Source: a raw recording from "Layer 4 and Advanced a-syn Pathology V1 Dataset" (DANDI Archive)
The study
Alpha-synuclein preformed fibrils, which seed Lewy-like aggregates, were injected into mouse primary visual cortex (V1). Neuronal calcium was then imaged there in vivo, in layer 4 at 3-6 months after injection and, in another mouse line, at a later stage of pathology.

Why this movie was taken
It is one of many runs collected to follow V1 activity after injection. It shows live Scnn1a-Cre:GCaMP8s mouse 1998 at 3 months; the file does not say whether this mouse received fibrils or was a control. The run is labelled DG, read as drifting gratings, but stimulus times are not stored. GCaMP8s, targeted mainly to layer 4 excitatory neurons, brightens when they fire; it does not label aggregates. Left: two-photon fluorescence, fixed contrast. Right: the same field as dF/F above each pixel's 30th percentile in this clip, black 0% to white +80%; fine speckle is noise and embossed edges are tissue motion. Imaged at 10 Hz, 4 raw frames averaged, so 0.4 s per frame; 150 frames, 0-59.6 s, excerpted from a longer run (raw frames 268-867 of 1500). Frames were rigidly aligned, smoothed and downsized; bleaching is uncorrected. Depth and scale are not recorded; the view may be rotated or mirrored.

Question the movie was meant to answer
How does calcium activity in this field vary across cells and over time during the visual stimulation run?

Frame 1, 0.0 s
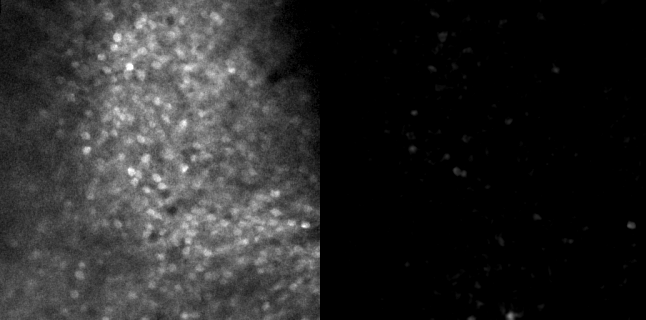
This is a patch of mouse primary visual cortex in which the labelled cells are mainly layer 4 excitatory neurons, seen as closely packed round somata in a hazy glow that probably comes from their dendrites, axons and out-of-focus cells. In V1 generally, these neurons receive thalamic input and pass it to other layers, while local inhibition keeps their firing sparse. A spike opens voltage-gated calcium channels; the calcium binds GCaMP8s, which brightens quickly and fades over some hundreds of milliseconds as calcium is cleared. Drifting gratings should drive different cells according to their preferred orientation, direction and position in visual space. The study asks whether alpha-synuclein aggregation alters such activity, but this mouse's treatment is unknown and aggregates are not labelled.

At this moment the population is mostly quiet. Most somata sit near their own baseline, and only a scattered few are modestly raised, including one compact cell in the close-up and an adjacent pair elsewhere. Many resting-bright cells show little dF/F, so their brightness probably reflects indicator level, resting calcium or focus rather than current firing. Dark gaps among the somata may be vessels or unlabelled cells, and the dim flanks may be vessel shadow or weak expression. Whether a grating is on is unknown.

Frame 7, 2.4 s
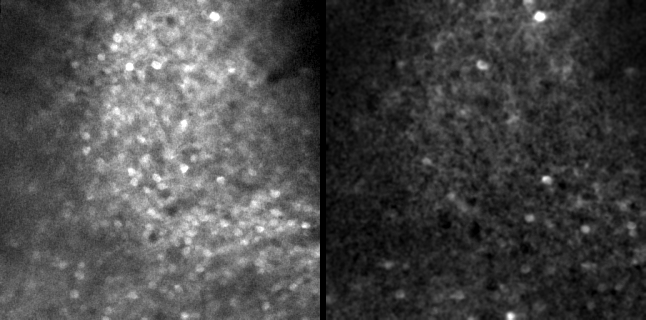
Activity passes from one sparse set of neurons to another rather than recruiting the whole population at once. The adjacent pair raised at the start sinks into the background by 0.8 s, as a few separated somata rise. One of these, in the dense band of cells toward the lower flank, peaks near 1.2 s and fades over about a second, which fits a short burst of spikes followed by calcium clearance. By 2.4 s other cells dominate: one near the upper edge and two more within the dense region jump within a single 0.4 s frame. A cell at the lower edge stays raised throughout, suggesting repeated firing.

The diffuse signal also rises by 0.8 s, dips at 1.6 s and is higher again at 2.4 s. Shared input to dendrites and axons could cause this, but because it reaches even the dim flanks, a small focus or brightness change may contribute. The handover could reflect differing grating preferences or spontaneous firing; stimulus timing is needed to tell.

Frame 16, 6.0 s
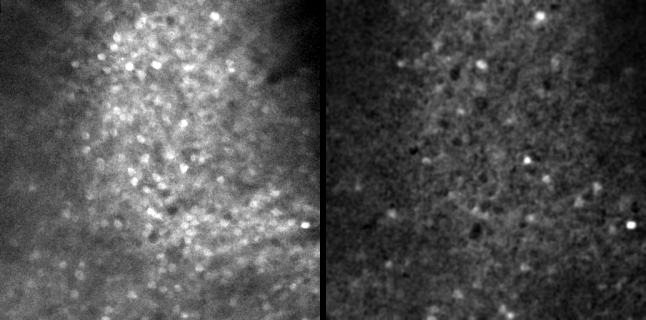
Activity now lasts longer in several neurons, so the earlier quick handover is only part of the picture. A compact soma in the dense region and another at the field's edge switch on strongly by 3.2 s and are still raised at 6.0 s. The cell near the upper edge, which jumped at 2.4 s, also stays near the top of the dF/F scale until 6.0 s. Single calcium transients should fade sooner, so these cells are probably firing repeatedly, as under a lasting preferred stimulus or in an ongoing spontaneous bout. Another upper cell peaks at 3.2 s, falls to about half, then rises again by 4.8 s, suggesting a second burst.

Around 4.0 s, neurons and diffuse signal in the upper dense region rise together, and recruitment broadens until about 5.2 s, with several separate somata standing out at 4.8 s before mostly sinking back by 6.0 s. Because this rise spares most of the lower field, shared input to local dendrites and axons explains it better than a field-wide brightness change, though local tissue movement could contribute.

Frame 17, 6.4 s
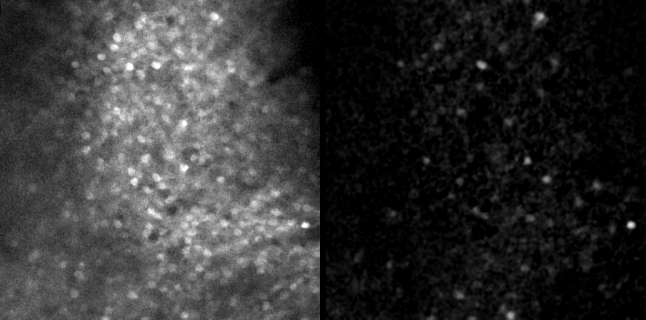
Firing continues in a few neurons while the glow around them collapses. Within one 0.4 s frame, dF/F falls toward baseline across the dense region and the dim flanks alike, and fluorescence drops by about a tenth in almost every silent soma too. A depth shift should blur some cells and reveal others, but the somata keep their sharpness and relative pattern. Cell contrast also falls less than the haze, so dimmer light alone does not explain the drop. A fall in shared dendritic, axonal and out-of-focus activity therefore fits best; in mouse V1, layer 2/3 neuropil fluctuations can be coherent over at least 200 μm [PMC5519560]. Dark, cell-sized patches vanish from dF/F as the glow goes, as expected if they were silent somata against brighter neuropil. A light change may still contribute.

Against that fall, the field-edge soma, the upper cells and one cell in the dense region stay clearly raised, so their signals are local and probably reflect continued firing or calcium not yet cleared. The brighter dense-region soma weakens most, partly because the shared haze has gone.

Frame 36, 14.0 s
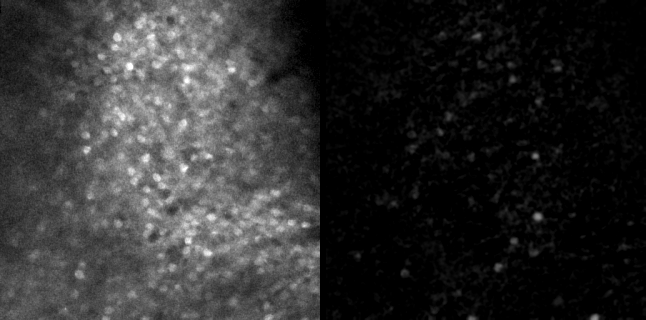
The active set turns over almost completely. By 7.6 s most somata have gone quiet, but the field-edge neuron is still bright. It fades by 8.8 s and is near baseline by 11.6 s, so its firing bout probably lasted more than 4 s before calcium was cleared. Other neurons then take over in turn: a soma beside the dark gaps jumps at 8.0 s, peaks near 9.2 s and is nearly gone by 10.4 s. After the quietest moment so far, at 10.8 s, a central soma and another at the lower edge jump by 11.6 s and stay bright past 12.8 s, suggesting repeated spiking. At 12.8 s more cells join, including one in the upper dense region and one in the lower band; by 14.0 s the upper cell has sunk back, while the lower-band and lower-edge cells remain clear.

Diffuse signal rises at 8.8 s and again at 12.8 s, with lulls near 7.6, 10.8 and 14.0 s. The rises accompany recruitment of distinct somata, so shared input to dendrites and axons is plausible. At the lulls even the background speckle almost vanishes because fluorescence is low across the whole field, without visible loss of focus; a light change could add to this. Changing gratings or spontaneous bouts could both produce this turnover.

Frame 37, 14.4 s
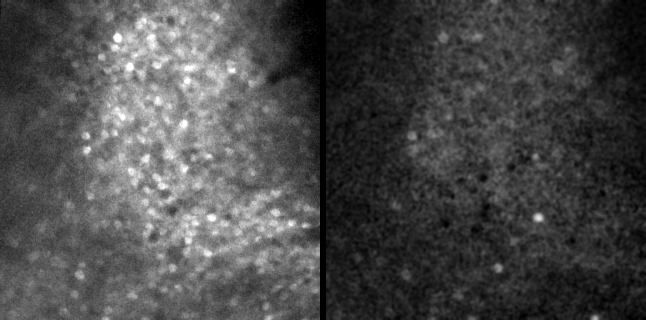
The glow across the patch rises abruptly within one 0.4 s frame, without a matching burst from the somata. It reaches the weakly labelled flanks, and silent somata brighten too, by roughly 14%, with none of them dimming. They stay sharp and gain little extra contrast against their surroundings, so neither a shift in depth nor brighter light alone fits well. A shared surge in dendrites, axons and out-of-focus cells is the better reading, for example from a grating or arousal. The dark, cell-sized spots in dF/F near the unlabelled gaps are then probably quiet somata that rise less than the neuropil around them. The rise is stronger in the dense upper and central tissue than in the lower flank, which also suits a neural source, though a small light change cannot be excluded.

The lower-band neuron and another soma below it stay clearly raised, suggesting continued firing or uncleared calcium. The central soma now barely exceeds its surroundings. A few somata at the dense region's margin become more visible, probably as weak activity of their own.

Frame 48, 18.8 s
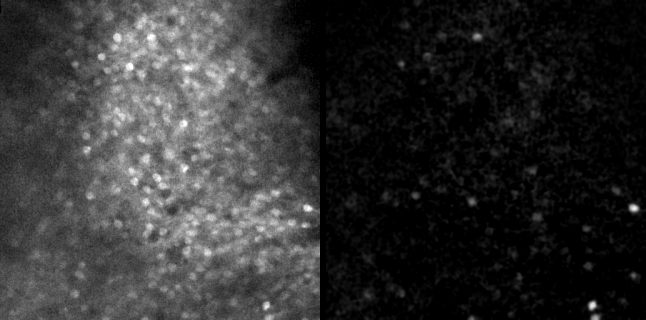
Neurons continue to fire in a relay of sparse, overlapping bouts. The lower-band soma strengthens to a peak near 15.2 s, falls to about a third of that by 18.0 s and is still slightly raised at 18.8 s, a decline slow enough to suggest spiking tapers off rather than stopping at once. A soma at the dense region's margin peaks at 16.0 s and fades more gradually. By 17.2 s a neuron at the field's edge has jumped from near baseline within one frame, probably with a strong spike burst, and a weaker cell beside the dark gaps has joined it. Both outlast the next second. A soma near the lower edge brightens by 18.0 s, and an upper cell, weakly raised at 15.2 s, is up again by 18.4 s.

The glow falls by 15.2 s, returns by 16.4 s, stays high until 18.4 s and then collapses, even on the flanks. Somata soften slightly at 17.6-18.0 s, where embossed edges mark brief tissue movement, but they are sharp both when the glow returns and when it collapses. Movement therefore cannot account for most of it, and shared diffuse activity fits better. The edge somata stay bright through the collapse, so their calcium signals are local. Sequential grating preferences or spontaneous bouts could both explain the relay.

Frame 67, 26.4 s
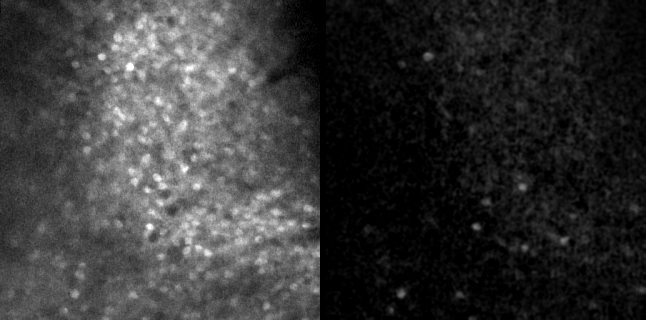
Firing passes through a near-silent moment and then moves to a new set of neurons. By 20.0 s the field-edge soma has lost about half its signal and most others are at baseline; fluorescence is low across the whole field, which deepens this lull. By 21.2 s several central and lower-band neurons have risen together, and the field-edge soma has briefly revived, which suggests shared drive. The lower-edge soma stays raised until 22.4 s and is faint by 24.0 s.

One central neuron remains raised from 21.2 to 26.4 s, so it probably keeps firing, while other lower-band cells peak more briefly. A soma beside the dark gaps peaks near 21.2 s, decays to baseline by 22.4 s, stays off for about a second, then jumps again to a stronger peak at 24.0 s and declines. Its decline starts before the diffuse rise at 22.4 s, and it remains absent at 22.8-23.2 s when that glow has gone, so two spike bursts explain it better than a focus shift. The glow falls, returns at 25.2 s and collapses again while somata stay sharp, favouring shared dendritic and axonal activity, with some light change possible. A grating change or a spontaneous bout could have started this new set.

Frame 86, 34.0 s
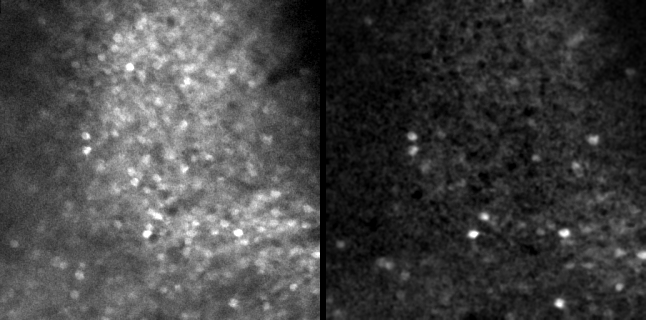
Two recruitment waves pass through the population, with a lull between them. By 27.6 s a central neuron and a soma beside the dark gaps strengthen, while a lower-corner neuron jumps from near baseline. The glow has almost vanished, so these signals are local firing. Two upper cells join at 28.8 s, and nearly all weaken by 30.4 s, although another diffuse collapse probably exaggerates that drop.

The second wave starts at 30.8 s, when a soma at the dense region's margin jumps as the glow surges, suggesting drive shared by cells and surrounding neuropil. Beside the dark gaps, a neuron just next to the earlier active one takes over at 31.2 s and stays near the top of the dF/F scale to 34.0 s. Both remain bright when the background goes dark at 31.6 s, so their signals are local. Another cell beside the gaps joins at 32.0 s, and the margin cell's neighbour follows by 32.8 s, when recruitment is broadest. As the central neuron drops out, further lower-band and edge cells appear by 34.0 s. Staggered onsets and nearby cells with different timing fit the mixed preferences known for mouse V1, but a spontaneous bout remains possible.

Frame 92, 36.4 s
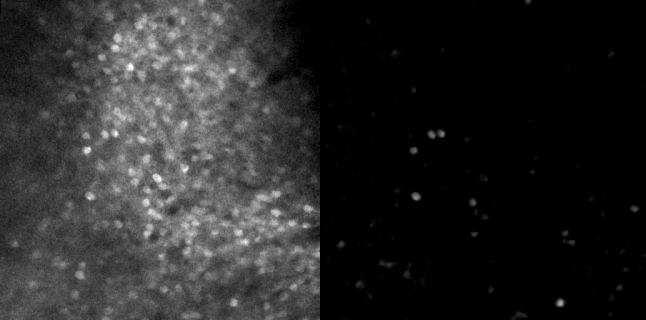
The second recruitment wave winds down and another small set of neurons takes over, with a probable tissue shift in between. The two cells beside the dark gaps are already weakening at 34.4 s, before the disturbance, so their firing is probably tapering off. At 34.8 s somata blur while the glow and dark spots surge, which fits the brain moving briefly out of focus; the exact onset of the next cells is therefore hidden.

As focus recovers by 35.6 s, an adjacent pair just inside the dense region's margin stands out, along with a soma farther down that margin and one near the field's edge. The upper of the two earlier margin cells has faded, while its neighbour persists. The lower-edge neuron stays raised throughout, suggesting repeated spiking. By 36.4 s the background is black even on the flanks, so a field-wide drop exaggerates the quiet. The pair and margin cells survive that drop, favouring local calcium signals, although a slightly different depth could have revealed some of them. A new grating or spontaneous firing could drive the handover.

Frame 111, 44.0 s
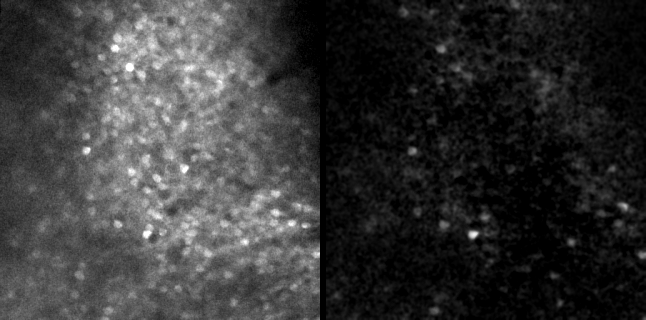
The outgoing set falls nearly silent, then a new bout recruits scattered neurons and winds down at different rates. By 37.6 s the adjacent pair has sunk almost into the background and the lower-edge cell has weakened. At 38.8 s a soma beside the dark gaps is already bright, although glow, dark spots and blurred somata suggest another focus shift that could hide other onsets.

The bout is broadest at 40.0 s: that soma is strongest, the upper margin cell returns beside its neighbour, and central and lower-band cells join. An elongated patch outside the dense region, perhaps a neurite or out-of-focus cell, also brightens and fades by 42.8 s. The upper margin cell declines sooner than its neighbour, while the soma beside the gaps stays bright through the field-wide collapse at 42.8 s and to 44.0 s. More than 5 s of elevation suggests repeated spiking. The glow's return at 44.0 s remains ambiguous, but one upper soma stands out above it. A grating or a spontaneous bout could drive this recruitment.

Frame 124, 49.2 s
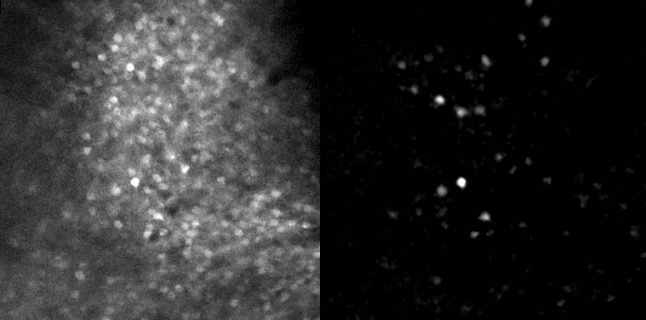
Firing passes through two groups in the upper dense region and then spreads to central neurons. By 44.4 s the upper soma strengthens and an adjacent pair near it jumps, as several lower-band cells join. These fade over the next one to two seconds. The long-active soma beside the dark gaps drops to about two thirds of its signal but then holds there past 47 s and is still raised at 49.2 s, so its bout has now lasted about 11 s, or a chain of shorter bursts has. A nearby trio is raised by 45.2 s, sinks by 47.6 s, then recovers, with one member strongest near 49.2 s. That member falls from 46.8 s while the glow is still at its height, so two bursts explain its dip better than the later loss of glow, though a small tissue shift around 47 s may contribute.

A second cell beside the gaps climbs steadily from about 46 s. By 47.6 s a central neuron has risen from background to become one of the two brightest active cells. Both remain raised at 49.2 s, the central one almost undiminished, suggesting repeated spiking. Because even the flanks are black by then, these signals stand out as local calcium. Again, a grating or a spontaneous bout could be responsible.

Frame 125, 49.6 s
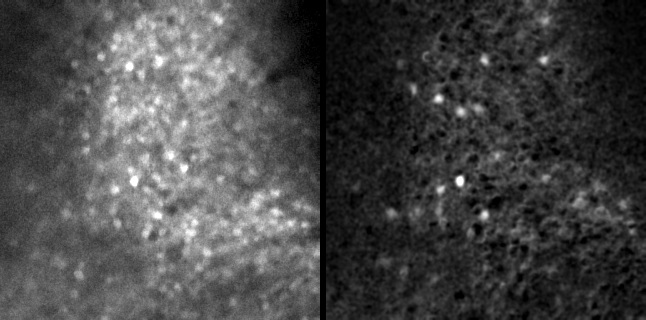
The same small set of neurons stays active across this 0.4 s step, while the tissue around it shifts slightly. The brightest central soma, its weaker neighbour, the cell beside the dark gaps, the upper trio and two upper cells all remain raised, so they are either still firing or holding calcium not yet cleared. The central soma sits at the top of the dF/F scale, so a modest decline or increase there could be hidden.

The surrounding glow jumps from almost nothing and reaches the flanks. Here, unlike at most earlier glow rises, many somata soften in raw fluorescence and dark, cell-sized spots and rings appear among them, so some brain movement through the focal plane is likely. Loss of a second soma beside the gaps and of a small upper-edge cell may therefore be defocus rather than silence. Yet the silent somata all brighten together, and similar glow rises came without blur, so shared dendritic and axonal activity probably adds to it, perhaps with arousal accompanying a movement. A broad patch in the lower band rises more than its surroundings; such activity or refocused cells could explain it.

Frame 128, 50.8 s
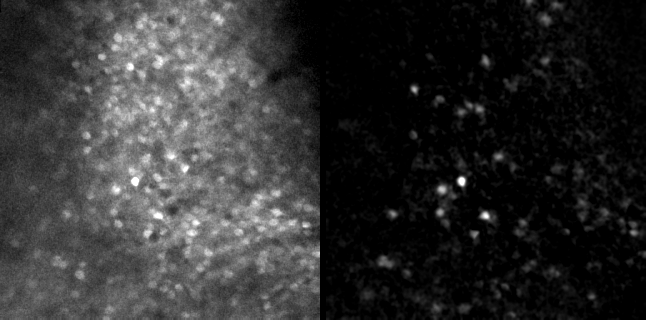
Activity shifts downward within the patch, as the upper neurons wind down while the central group keeps firing. The upper trio fades from about 50.0 s, its strongest member falling most, and one of the two upper cells nearly disappears by 50.8 s. Much of this fading comes before the glow collapses, so declining spiking with calcium clearance is likely, though refocusing may contribute.

The brightest central soma stays at the top of the scale, now more than 3 s after it rose, and its neighbour and the cell beside the dark gaps stay strong, suggesting repeated spiking. Another central neuron, already weakly raised, peaks at 50.0 s and then weakens, which fits a brief burst. A soma below the bright pair and two in the lower flank also emerge, but focus is recovering, so they may be newly revealed. A second soma beside the gaps is visible again, supporting the earlier defocus reading.

By 50.8 s the glow has vanished even from the flanks with no further loss of sharpness, so fading shared activity or a light change is more likely than movement. These somata still stand out as local calcium signals.

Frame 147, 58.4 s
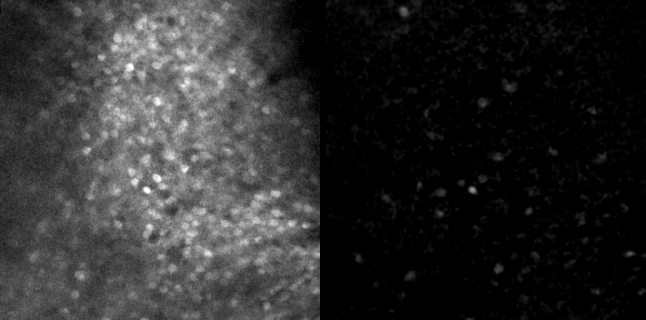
Firing narrows to a single central neuron, then passes to the cell beside it. The neighbours active at 50.8 s, including the soma beside the dark gaps, weaken by 52.0 s and are nearly gone by 54.4 s, while the brightest central soma stays strong. It has now been raised for about 7 s, which suggests sustained spiking. The field-wide background drop at 54.4 s probably deepens the quiet but cannot explain this cell's persistence.

The handover overlaps: the first soma starts to decline by 55.6 s as an adjacent one begins to rise, and by 56.0 s the newcomer is at the top of the scale while the first is well below its earlier level but still raised. Both remain distinct in raw fluorescence, so a handover fits better than one cell moving sideways. Other upper, lower-band and edge neurons join through 57.2 s in one of the broader bouts of the clip; the glow rises with them and somata stay sharp, so most are probably firing under shared drive rather than drifting into focus. By 58.4 s the new soma has dimmed and most others are faint, so this bout is probably ending, with another field-wide drop adding to the decline. A grating change could have started it, as could spontaneous firing.

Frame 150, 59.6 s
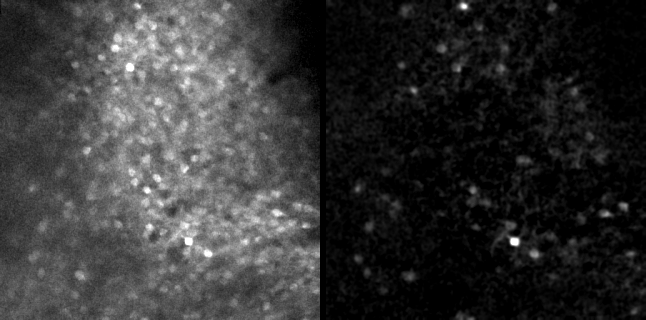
The network passes through a near-silent moment and then starts a new sparse bout just as the clip ends. At 58.8 s almost every cell is at baseline, although a field-wide drop that removes even the speckle exaggerates the quiet. By 59.2 s a soma beside the dark gaps and one at the upper edge have jumped together, with a weaker neighbour below the first and some lower-band cells. Both leading somata reach the top of the scale by 59.6 s, which fits strong spike bursts, while the central soma that took over at 56.0 s stays only weakly raised. Their simultaneous onset far apart in the patch suggests shared drive.

Somata stay sharp as the glow returns, and silent ones all brighten slightly, so the new signals are more likely activity with a shared diffuse rise than cells brought into focus. A thin curved streak beside the first soma could be its dendrite or a motion edge along the gap.

Over the minute, V1 activity remains a relay of overlapping bouts, mostly sparse. Without stimulus times or treatment, neither grating tuning nor any alpha-synuclein effect can be read from it.

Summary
Labelled neurons, mainly layer 4 excitatory cells, fire in sparse bouts that pass from one small set to another. In V1 generally, thalamic input excites such cells and inhibition limits how many fire; spikes admit calcium, which brightens GCaMP8s.

The patch starts mostly quiet, then small sets take turns, with lulls near 7.6, 10.8, 19.6, 37.2, 54.4 and 58.8 s. Recruitment is broadest at 4.0-5.2 s, then at 32.0-32.8, 44.8 and 56.0-57.2 s. Some cells fade within about a second. Others outlast many seconds, including a central neuron raised for about 8 s from 47.6 s, after which its neighbour takes over by 56.0 s, and a soma beside the dark gaps raised from 38.0 to at least 49.2 s. A new bout begins at 59.2 s.

Diffuse glow repeatedly rises and collapses, even on the flanks (6.4, 14.4, 34.8, 49.6 s). It blurs somata clearly only at 34.8 s and more mildly at times such as 49.6 s, so movement explains only part of it. Elsewhere somata stay sharp, and cell contrast changes only about half as much as the haze, so shared activity in dendrites, axons and out-of-focus cells probably dominates, with some light change possible. More cells tend to be active when the glow is high.

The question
Partly answered. Activity varies strongly across cells: even at the broadest moment about 50 of 262 cells that were active at some time in the clip are raised, and neighbours can differ. It also varies over time, since the active sets at 14.0, 34.0, 49.2 and 59.6 s are largely different, and bouts last from about one to more than ten seconds. Weaker cells are less reliable because haze and occasional focus shifts can hide or reveal them; somata that stay bright through the glow swings are the firmest evidence of firing.

The clip cannot show whether gratings caused these changes: stimulus times are missing, the onsets show no clear regular rhythm, and spontaneous activity could look similar. It also cannot show an alpha-synuclein effect, because treatment is unknown and there is no control.

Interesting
1. Neighbouring neurons take turns, beside the dark gaps at 27.6-34.0 s and centrally at 54.4-56.0 s. They may differ in grating preference or compete through local inhibition. The timing difference is fairly certain, the cause is not. Stimulus logs, repeated trials and silencing of inhibitory cells could test it.

2. A few neurons stay raised for 7 s to more than 10 s, sometimes with several peaks, while others fade within about a second. Lasting preferred stimuli, successive bursts, recurrent excitation, hyperexcitability or slow calcium clearance could explain this, and slow focus drift may lengthen the weaker ones. Long elevation is clear; sustained spiking is probable. Simultaneous cell-attached recording, with fibril and control mice compared, would separate these.

3. The diffuse glow swings across the whole patch within one or two frames and tends to rise with the number of active cells. Neuropil fluctuations in layer 2/3 of mouse V1 can be coherent over at least 200 μm [PMC5519560], so a shared input or arousal signal is plausible here. The swings are certain, their source is only probable. A second, calcium-insensitive label and a record of running and pupil size would separate neuropil activity from movement and light changes.

